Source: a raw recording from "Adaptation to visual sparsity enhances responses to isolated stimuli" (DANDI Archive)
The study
The authors image genetically targeted neurons of the motion-vision pathways in living, head-fixed fruit flies viewing light and dark patterns, and ask how ON (brightening) and OFF (darkening) pathways adapt to stimulus sparsity, that is, whether contrast changes are rare and isolated or dense.

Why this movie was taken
It is one of many recordings across cell types, collected to compare responses to different stimulus statistics; it was not chosen for what it shows and may be uneventful. A female Drosophila, 2-7 days old, expresses the calcium sensor GCaMP6f (brighter = more calcium) in a subset of direction-selective T4/T5 neurons (SPARC labelling; R59E08 SPARC-D-GC6f, R42F06). One two-photon plane of the optic lobe, 930 nm excitation. Top: fluorescence, background subtracted. Bottom: change from each pixel's median in the clip (grey none, white brighter, black dimmer). One minute, starting 15.2 min into a 17 min recording; 195 frames, each averaging 4 raw frames, about 0.31 s apart at the stated 13 frames/s (the file also carries a conflicting rate of 3). Stimulus identity and times, scale and orientation are not recorded. Speckle is photon noise; paired black and white edges may be tissue motion; faint stripes may be stray stimulus light. Smoothed; one fixed contrast; bleaching not corrected.

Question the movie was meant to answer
Does calcium in the labelled T4/T5 neurons change during this minute, and if so where, when and in which direction?

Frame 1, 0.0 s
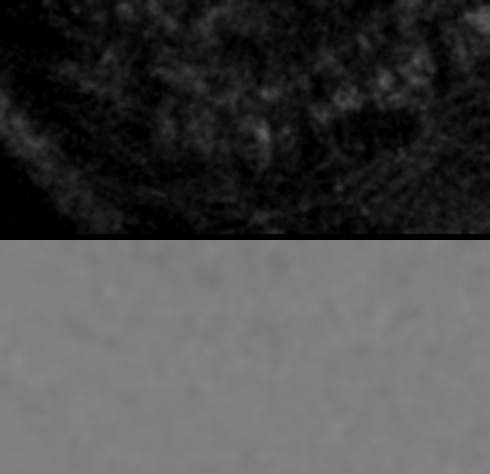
T4 and T5 are the fly's first direction-selective neurons. From other work, T4 dendrites in the innermost medulla layer compare ON inputs from neighbouring points in visual space, and T5 dendrites in the first lobula layer do the same for OFF inputs. Both send axons to the lobula plate, where four layers each represent one direction of motion. Excitation lets calcium in through voltage-gated channels and probably cholinergic receptors, and GCaMP6f reports it within a few hundred milliseconds, decaying somewhat more slowly. The experiment asks whether these responses are rescaled when contrast changes are rare rather than dense; this clip can show only whether calcium moves, since the stimulus is unknown.

At the start the labelled neurons are near their baseline for this minute: the change map is almost uniform, with only faint mottling at the level of photon noise. Resting GCaMP6f is dim and patchy, as expected if SPARC labels only a subset of cells. Small clumps border a dark, unlabelled pocket, and are probably clustered neurites or terminals, though I cannot assign them to a neuropil layer or separate T4 from T5. The diffuse band along the tissue margin may be autofluorescent tissue, or a rind of labelled cell bodies: T4 and T5 cell bodies lie in the lobula plate cortex and send fibres inward from there (PMC6797552). Quiet here means close to the median, not necessarily silent: steady activity would look the same.

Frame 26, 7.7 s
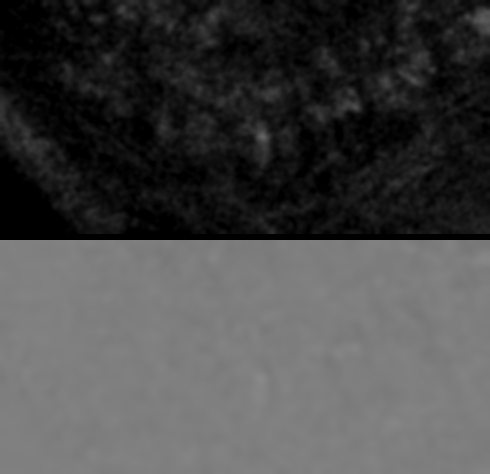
The labelled neurons fire brief calcium transients one group after another, so activity crosses the neuropil in about three seconds. The group nearest the marginal band starts to rise at about 2 s and is strongest at 2.5–2.8 s. By 3.7 s it has faded and branched neurites deeper in the array are at their peak, and the central clump peaks last, at 5.5 s, about as strongly as the group before it. All are near baseline by 6.5 s and remain so now. These are large increases with no paired dark edges, so tissue motion cannot explain them.

T4/T5 arbors are known to be retinotopic, so an edge or bar sweeping across the visual field probably drives each column in turn, with GCaMP6f falling once it leaves. Without stimulus times, I cannot exclude other causes. Thin processes and fainter patches farther from the main clusters brighten with them, probably axons and second arbors of the same cells. The clumps beside the dark pocket show no clear response; they may prefer another direction or lie outside the stimulated region.

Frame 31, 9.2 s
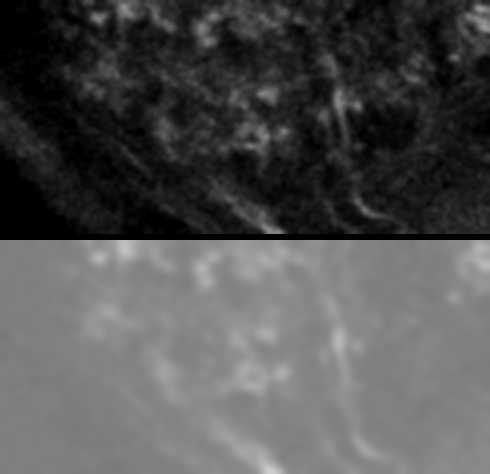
The labelled neurons now respond together rather than in sequence. All are at baseline at 8.6 s; by 8.9 s calcium has risen in the central clump, in arbors on both sides of it and in long thin processes, and by 9.2 s most are brighter still, with a distant cluster at the far edge joining strongly. Rises this fast and widely shared suggest common drive, probably a wide-field stimulus such as a grating starting to move, which would excite many columns at once. A fly-wide change of state is possible too.

The unbranched processes, one passing the dark pocket and a bundle nearer the margin, are probably axons or connecting neurites carrying calcium along their length. They grow brighter in place without dark partners, and the pocket and resting clumps have hardly moved, so sideways tissue motion is unlikely, though a small focal shift cannot be excluded. Most clumps above the pocket again change little, which fits different direction tuning but does not prove it. The marginal band does not brighten, so whatever it contains does not share this response.

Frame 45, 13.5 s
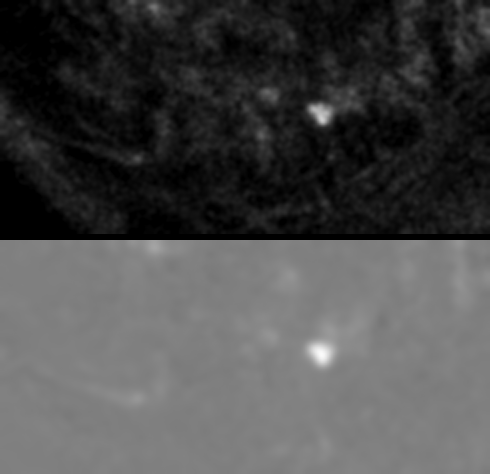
The shared response breaks up, and calcium moves through different subsets of the labelled neurons. The long processes fade first and are nearly gone by 10.8 s, while the distant cluster peaks at 9.8 s. By 10.8 s a row of patches beside that cluster is at its brightest, so there the order runs back toward the margin, and oblique neurites in the central clump are bright. They stay raised through 12.0 s, longer than the early sweep's transients, then fade by 12.9 s. GCaMP6f decay alone would not light new structures, so these cells are probably receiving fresh input, perhaps from motion in another direction or place. The tissue also slides sideways by most of a thin fibre's width between about 10 and 12.5 s, which could bring some oblique neurites into view but is too small to explain the far cluster and its row.

At 13.5 s one compact clump at the pocket's edge brightens strongly, while most others stay near baseline. It was dim there at 12.9 s, and the tissue is back in place by now, so it was not carried in from the side. This clump can respond, which supports different tuning or receptive-field position, although spontaneous activity is possible. A curved process near the margin also brightens faintly; a small focal shift could contribute there.

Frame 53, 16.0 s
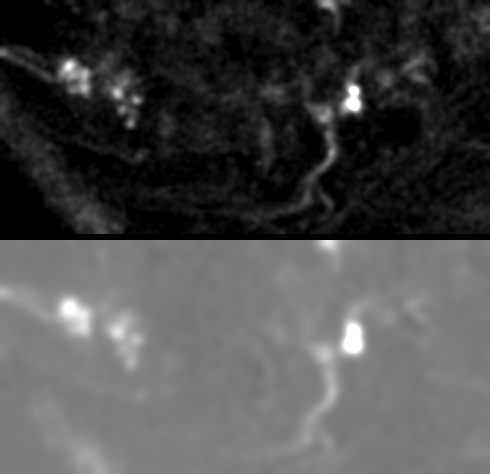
Calcium now rises in several small groups of labelled neurons in turn. The pocket-edge clump stays bright from 13.5 to 15.1 s, then fades. Its immediate neighbour, a pair of beads, starts to rise by 15.1 s and is the brightest structure from 15.7 s. An oblique central neurite and the curved process joining it peak near 14.5 s. The outer cluster near the margin and its incoming process light up by 15.7 s, and a beaded cluster beside it by 16.0 s. Those beads are probably synaptic swellings.

Neighbouring cells taking turns fits small receptive fields seeing local motion, but the order across the tissue is not one simple sweep.

The winding process below the pocket-edge clump keeps brightening as that clump dims, which is odd if they are one cell, so it may belong to the paired beads or to a cell out of plane. The marginal band brightens too, to about one and a half times its resting level. The pocket and resting clumps stay in place to within about a third of a fibre's width, so sideways movement does not explain this. A small change of depth remains possible, but if the band holds labelled cell bodies, calcium in them would brighten it as well.

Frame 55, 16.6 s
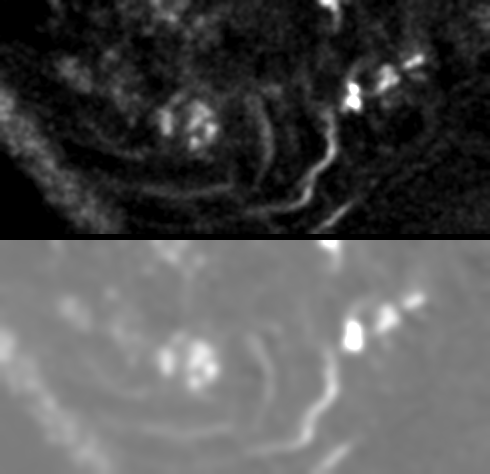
The labelled neurons pass activity inward from the marginal side, one group to the next about every 0.3 s. The outer cluster and its incoming process fade, the beaded cluster dims after it, a small patch farther in appears at 16.3 s, and a larger clustered arbor beyond that is bright by 16.6 s. The order repeats the first sweep, and this larger arbor has much the same branching pattern as the one lit near 4 s, so the same columns are probably being driven again by a moving edge, faster this time. The clumps above the dark pocket also brighten, while the paired beads at its edge stay intense.

The marginal band rises to nearly three times its resting level, new segments of thin fibre appear, and a side branch of the winding process disappears. Tissue moving in depth could expose or hide thin fibres. However, the pocket keeps its place, and a focal change would not light the arbors in the same order twice, so calcium is the better reading for them. A long fibre now runs from the winding process toward the band, which fits cell-body fibres leading to labelled cell bodies there.

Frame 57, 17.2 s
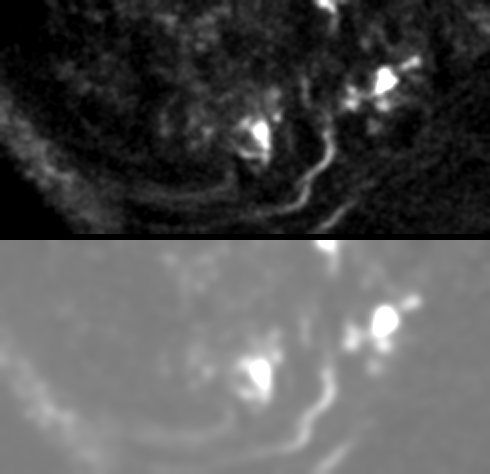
The labelled neurons hand the strongest signal on again, at two sites at once. The clustered arbor fades steadily from 16.6 to 17.2 s, while the central clump next to it, deeper from the margin, goes from faint to intense. Beside the dark pocket, the paired beads dim as the clump above them becomes the brightest there, with a thin bridge between the two. Successive columns responding to a moving edge would do this, and the first pair extends the progression away from the margin. The clump above the pocket changes little in outline as it brightens, so calcium entry is plausible there; if so, its earlier quiet did not mean it was unresponsive.

At the central site a long, smooth process at 16.6 s gives way to a hooked branch and then a compact arbor with fine twigs. This arbor has nearly the same shape as the one that ended the first sweep at 5.5 s, so it is probably the same arbor filling with calcium rather than a new depth, although the loss of the long process leaves some focal change possible. The marginal band peaks at about three times rest at 16.9 s and then dims, while the winding process stays bright and only slightly dimmer.

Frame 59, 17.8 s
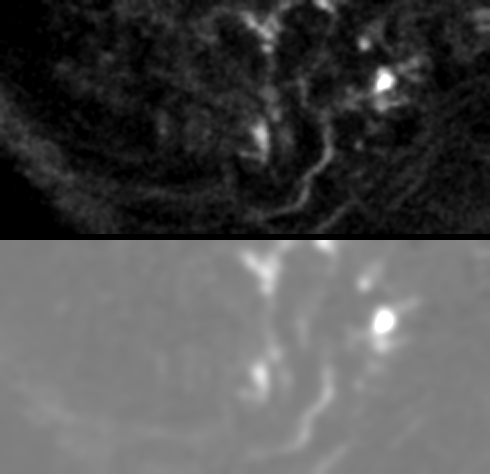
Most labelled structures lose signal together while two new sites light up. The central clump fades substantially in about 0.6 s without losing its basic shape, and the winding process, the short fibre beneath it and a bright process cut off at the deep edge of the plane dim as well. GCaMP6f decay is fast enough for this. The marginal band fades in step, as it would if it shares these cells' calcium; a small return in depth could add to the loss, but the pocket and central clump have hardly shifted.

Farther from the margin than the central clump, a Y-shaped neurite appears by 17.5 s and grows brighter by 17.8 s, with a faint beaded line leading from it toward that clump. This rise runs against the general dimming and extends the earlier progression, as a moving edge reaching another column would. A new depth could equally expose this branch, and the beaded line might mean both belong to one cell.

Beside the pocket, the upper clump stays brightest but shrinks as its neighbours fade. A small spot beyond it brightens only at 17.8 s, too briefly to interpret.

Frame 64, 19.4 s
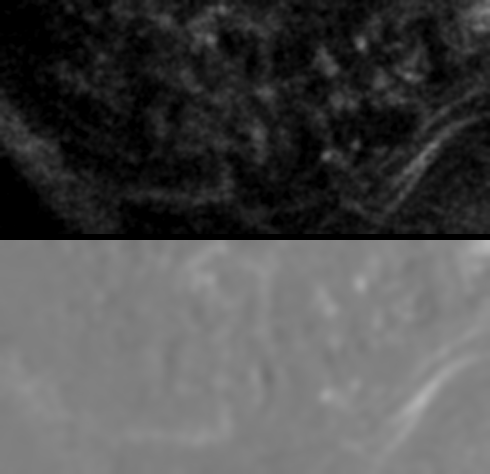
The strong responses end and most labelled neurons return close to their baseline. The upper clump beside the pocket falls to a small fraction of its signal within about a second, while the Y-shaped neurite fades more slowly and is nearly gone at 19.4 s. This fits calcium being cleared and GCaMP6f decaying after the input ends. The small spot beyond the upper clump stays bright through several frames, so it was not noise.

Against this decline, a bundle of parallel, unbranched fibres, probably axons, brightens from 18.2 s and stays up. I doubt this is mainly calcium: its visible stretch lengthens and curves along the pocket as the winding process disappears except for a spot, and no strong arbor response accompanies it except a late rise in the far-edge cluster. The pocket and resting clumps also slide sideways by up to half a fibre's width between 17.8 and 19.4 s, so the tissue is moving. If it shifts in depth too, it would slice the tract differently and do this.

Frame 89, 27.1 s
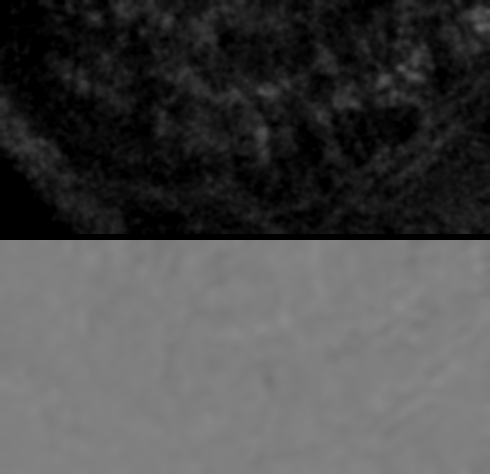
The labelled neurons give one more local response and then settle at baseline. A branched arbor deep in the neuropil, far from the thin fibre joining the marginal band, is already slightly raised at 19.4 s. It is strong at 20.6 and 21.8 s, fades through 23.4 and 24.6 s, and is near baseline by 25.8 s. GCaMP6f decay alone should be faster than this, so the cells probably receive prolonged or repeated input.

Tissue movement still contributes: the pocket and resting clumps stay displaced by about a third of a fibre's width, and the unbranched bundle collapses by 20.6 s, as different fibre segments appear below the pocket, then returns faintly from 23.4 s. A small shift in depth would do this more readily than axonal calcium. The marginal band and its fibre also brighten at 20.6 s, to about one and a half times rest, and have mostly faded by 23.4 s, while the arbor is still raised; that could be movement or calcium in cell bodies.

By 27.1 s arbors, fibres and band all match their median, so the tissue has nearly returned to its usual place and activity has subsided. The clumps above the pocket keep their resting signal, so calcium has not dropped below baseline.

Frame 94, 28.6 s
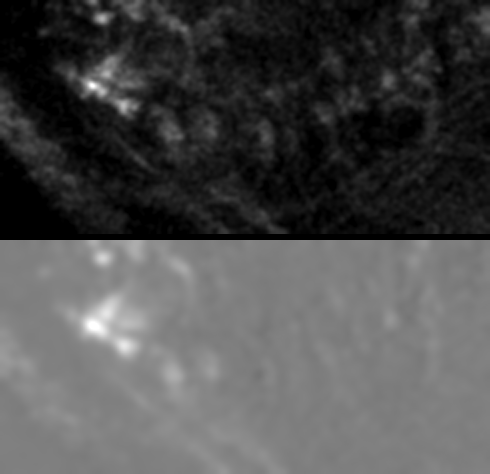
The labelled neurons respond again after about two seconds of quiet, and activity again starts in arbors near the marginal band, as in the first sweep. One elongated arbor rises from baseline at 27.7 s to intense, beaded signal by 28.3 s, in nearly the pattern it showed near 2.8 s. By 28.6 s it has added a fan of branches pointing inward, while separate patches farther along the array and two rounded clumps deeper in the neuropil join more weakly. This inward recruitment fits an edge reaching successive retinotopic columns, though stimulus times are missing. The beads are probably synaptic swellings.

A thin, straight process, probably an axon, brightens with the arbor but fades by 28.6 s while the arbor stays bright; I cannot see them join. The marginal band brightens to about one and a half times rest by 28.6 s. The tissue moves sideways by about a third of a fibre's width, but the pocket keeps its outline, so movement might contribute to the finest branches and fibres and cannot account for the arbor. The clumps around the pocket change little, so this response is local.

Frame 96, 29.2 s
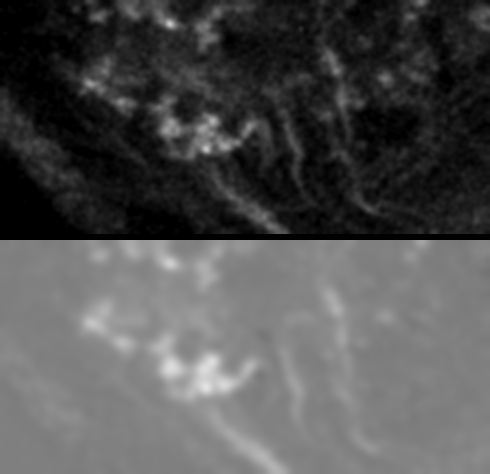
The active zone in the labelled neurons moves inward, away from the marginal band, one group handing over to the next within about 0.3 s. The first arbor loses much of its signal by 28.9 s as the two weakly recruited clumps beyond it become an intense, beaded horseshoe. By 29.2 s the half nearer the margin is dimming, and the signal extends along a hooked branch on the inner side. A second, separate row of patches advances inward at the same time, its brightest point passing to the next patch by 28.9 s and another joining by 29.2 s. Two rows stepping together fit a moving edge crossing matched retinotopic maps, perhaps two arbors of the same cells, though I cannot trace connections.

A thicker process pointing toward the horseshoe brightens with it, and long thin fibres beside the dark pocket follow, probably axons carrying calcium. The marginal band is still raised and begins to dim only after 28.9 s. The pocket and fibre layer stay within about a third of a fibre's width of their resting place, so sideways movement is too small to explain the handover, but a small depth shift could still help expose the thin fibres and hooked branch.

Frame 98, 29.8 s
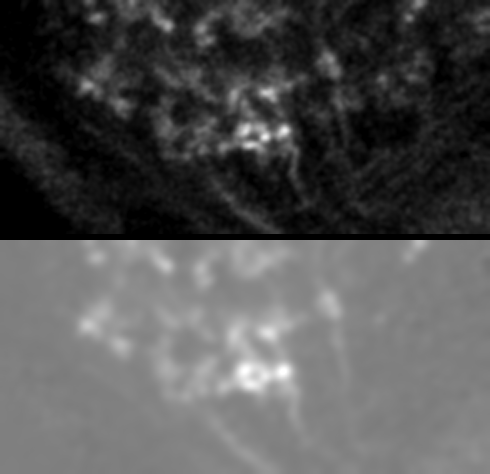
The labelled neurons keep passing activity inward, away from the marginal band, to a new group about every 0.3 s. By 29.5 s the horseshoe has dimmed and the hooked branch on its inner side is the brightest structure. By 29.8 s the peak has moved on to a ring of beads, probably synaptic swellings, and a separate bead beside it. A second tier of patches next to the ring brightens too, and the other row gains a diffuse inner patch, so both rows are still advancing. This regular stepping fits an edge crossing successive columns, with a lingering GCaMP6f tail behind it in the horseshoe and first arbor.

One thin fibre, already raised at 29.2 s, now appears to reach the separate bead, so it is probably that cell's neurite, lit before its arbor peaked. The thick process and the pocket-side fibre fade. The pocket and resting clumps stay in place as the beads intensify, which favours calcium, although the lost limb of the hooked branch leaves some depth shift possible.

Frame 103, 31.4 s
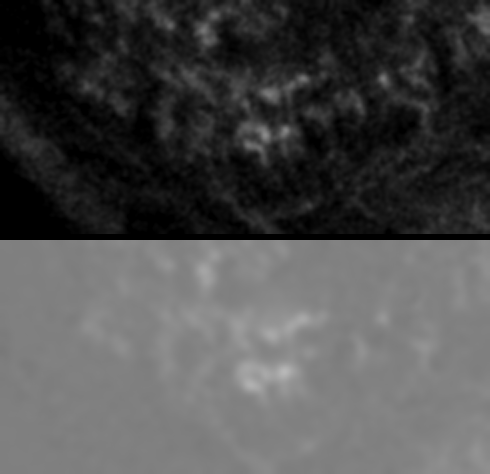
The inward handover between labelled neurons stops, and the response dies away where it ended. The ring of beads and its separate neighbour stay the strongest site from 29.8 s, hold most of their signal until about 30.8 s, and fade to a modest rise by 31.4 s. No equally strong group lights up farther in. The ring keeps its shape and place as it dims, so this is probably calcium clearance and GCaMP6f decay rather than lost focus. These beads stay lit longer than the groups before them, which suggests prolonged input, perhaps an edge that stopped or left the region sampled by this plane. The second row fades too, while only weak signals appear around the dark pocket.

Two parallel fibres beneath the pocket, probably axons, brighten from 30.2 s, peak near 30.5 s and are gone by 31.1 s. They appear as the bead's fibre disappears, so a depth shift remains possible, but the landmarks around them barely move, which leaves axonal calcium equally plausible.

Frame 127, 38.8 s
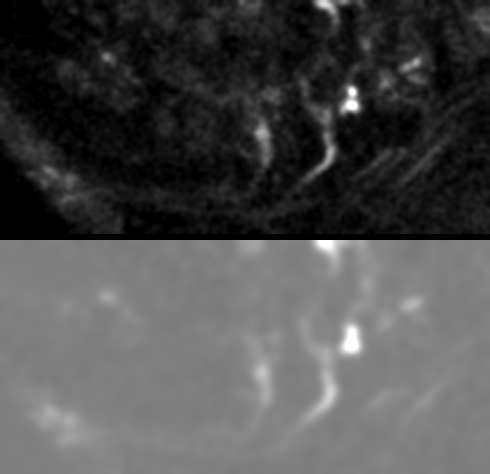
Calcium rises strongly in a new group of labelled neurons, beyond the clumps above the pocket, as the ring of beads finishes fading. The far-edge cluster comes first, rising at 31.7 s and peaking by 32.0 s, and a beaded column on its marginal side follows, peaking near 32.9 s. The cluster is down to about a quarter by 33.8 s, while the column fades more slowly and everything is at baseline by 36.3 s. The same cluster led the same neighbours near 10 s. This site lies farther inward than the ring, but its own order runs back toward the margin, so it does not look like the earlier edge simply travelling on; another stimulus or direction is likelier.

At 37.5 s the parallel fibres return without a strong arbor response, and at 38.2 s arbors near the marginal band give a brief, weaker rise. By 38.8 s the fibres have partly faded, while the paired beads next to the pocket-edge clump become very bright and the winding process and a second stem appear. The band brightens too, to over one and a half times rest, repeating the combination seen around 16 s. Resting structures stay in place, so the repeat probably reflects the same cells being driven again, with the band perhaps holding their cell bodies, though a small change of depth could help expose the neurites.

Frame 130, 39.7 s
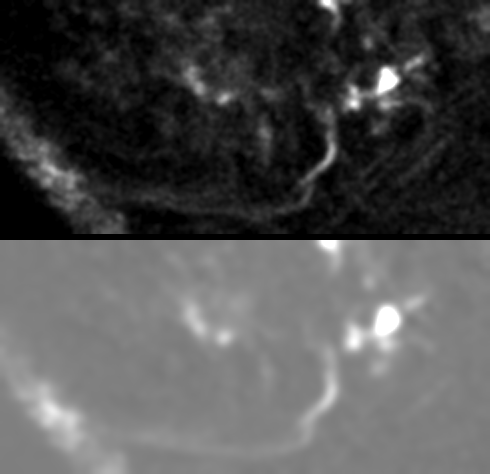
The strongest response passes from the paired beads at the pocket to the clump above them, the same handover as at 16.6 to 17.2 s. The upper clump rises from faint at 38.8 s to intense by 39.4 s, and the beads hold until then before losing much of their signal by 39.7 s. The pocket-edge clump, which led the earlier series, gives only a weak, brief rise at 39.1 s. A repeated order fits an edge crossing neighbouring receptive fields in the same direction again. However, a thin bridge again links the two, so they could also be parts of one cell.

A second, weaker handover runs the other way, toward the margin: a small central bead peaks at 39.4 s, then an elongated patch beyond it rises. These cells may map a different part of visual space.

The marginal band brightens steadily to about three times rest, the second stem and parallel fibres fade, and the winding process gains a continuation in a long thin fibre running to the band. The pocket and central clump hardly move and keep their resting pattern, so this is more likely calcium in a fibre and the cell bodies it leads to than tissue sliding; a small depth change cannot be excluded. The clumps' opposite changes also favour real calcium there.

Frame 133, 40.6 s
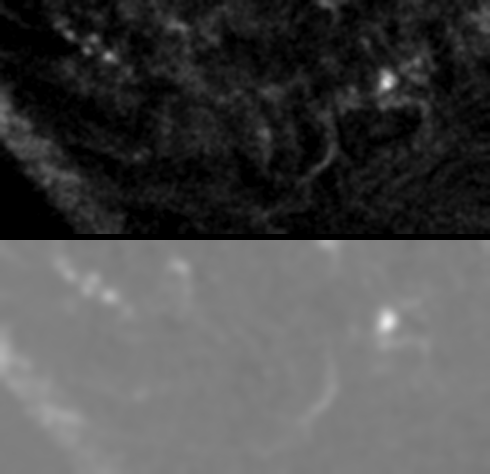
The labelled neurons continue the weaker handover toward the marginal band while the strong response beside the dark pocket decays. The elongated patch fades from 39.7 s. A thin oblique neurite extending from it and a row of beads nearer the margin appear by 40.0 s. The beads, probably synaptic swellings, peak at 40.3 s and are already dimming at 40.6 s. An edge moving opposite to the one inferred at 28 to 30 s would recruit columns in this order; oppositely tuned subtypes would then be expected to respond, but I cannot identify them here.

Beside the pocket, the paired beads fall almost to baseline while the clump above them shrinks in place but stays clearly raised, so they decay in the order they rose, as GCaMP6f would after successive inputs.

The marginal band peaks at more than three times rest near 40.0 s, just after the winding process, then both dim and the long thin fibre is nearly gone. This order fits calcium reaching cell bodies a little later than the neurites. A small return in depth could add to the decline, but resting structures have shifted by no more than about a third of a fibre's width. The bead row brightens as these fade, so it is a separate response.

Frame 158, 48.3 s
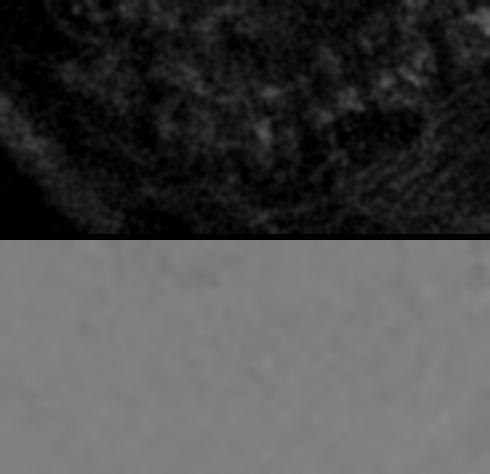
The labelled neurons clear their calcium and then stay quiet, with no new response from 44.3 s to 48.3 s, longer than the earlier pauses. The last active clump above the pocket drops from intense at 40.6 s to almost its resting level by 41.8 s, and the bead row is gone by then, as expected from calcium removal and GCaMP6f decay once input stops. The winding process also vanishes by 41.8 s and the resting structures are in their usual place.

One small patch inward of the bead row stays raised through 43.1 s and is barely above baseline at 44.3 s. That is slow for sensor decay and suggests continued input. The marginal band fades over the same seconds, which could mean slow calcium clearance in cell bodies or a residual focal shift.

T4/T5 are known to respond weakly to static scenes, so this is probably a gap between stimuli, or motion these cells do not prefer. Resting clumps keep their signal, so there is no visible drop below baseline.

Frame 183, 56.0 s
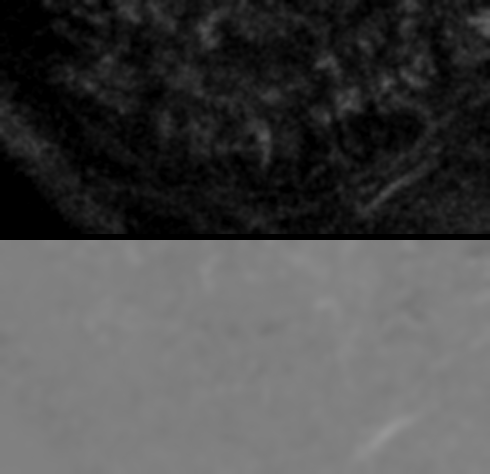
The labelled neurons end their long quiet, still unbroken at 50.8 s, with a response that runs toward the marginal band, opposite to the earlier inward sweeps. A small patch near the central clump stirs at 51.1 s, arbors deep in the neuropil above it rise at 51.7 to 52.0 s, and the peak then passes from group to group until two beaded groups nearer the margin are intense at 52.6 to 52.9 s and patches beside the band have joined by 53.2 s. Oblique fibres below the active groups, probably axons or connecting neurites, brighten with them. The whole passage takes about 1.5 s, as an edge moving back across the retinotopic map would. Clumps above the pocket then rise from 53.5 s and are strongest near 54.2 s while the marginal side fades, perhaps from a second motion signal.

The tissue also slides sideways by most of a fibre's width, furthest near 53.8 s and back by about 56.6 s, leaving paired dark edges near the pocket. The sequence began before that and spans a far greater distance, so calcium is secure, but the thin fibres are less so.

By 56.0 s the arbors are almost at baseline, but one straight fibre beneath the pocket has brightened alone. It could be an axon whose active arbor lies outside this plane, or a fibre brought into focus.

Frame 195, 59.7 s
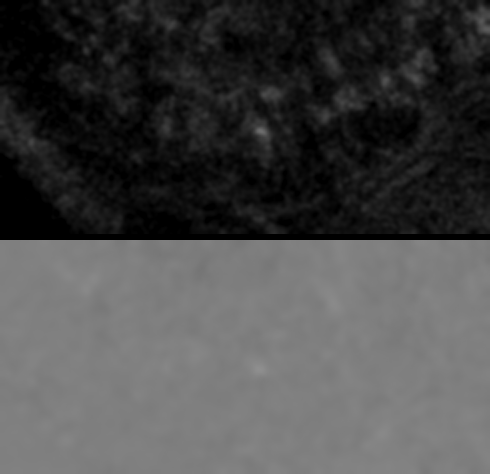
The labelled neurons give one last brief response and end the minute close to baseline. The lone fibre beneath the pocket stays raised through 57.2 s with no active arbor in view, so its cause remains open. At 57.8 s a beaded group on the marginal side, a central bead, a clump above the pocket and the winding process are all bright together, and the marginal band rises to nearly twice rest, repeating in part the combination near 16 and 39 s. The pocket and central clump stay where they were, so the repeat is more likely shared calcium, with the band perhaps holding labelled cell bodies, than tissue sliding; a small change of depth cannot be ruled out.

The responses end at different rates. The clump above the pocket peaks at 58.2 s, loses about half its signal by 58.5 s and is near rest by 59.1 s. The beaded group is gone by 58.5 s. The central bead holds until 58.5 s and declines slowly to a small rise at 59.7 s, so its input probably lasted longer.

Across the minute, calcium probably rose in repeated, local, transient bursts, with no clear drop below baseline or lasting shift; the stimulus responsible remains unknown.

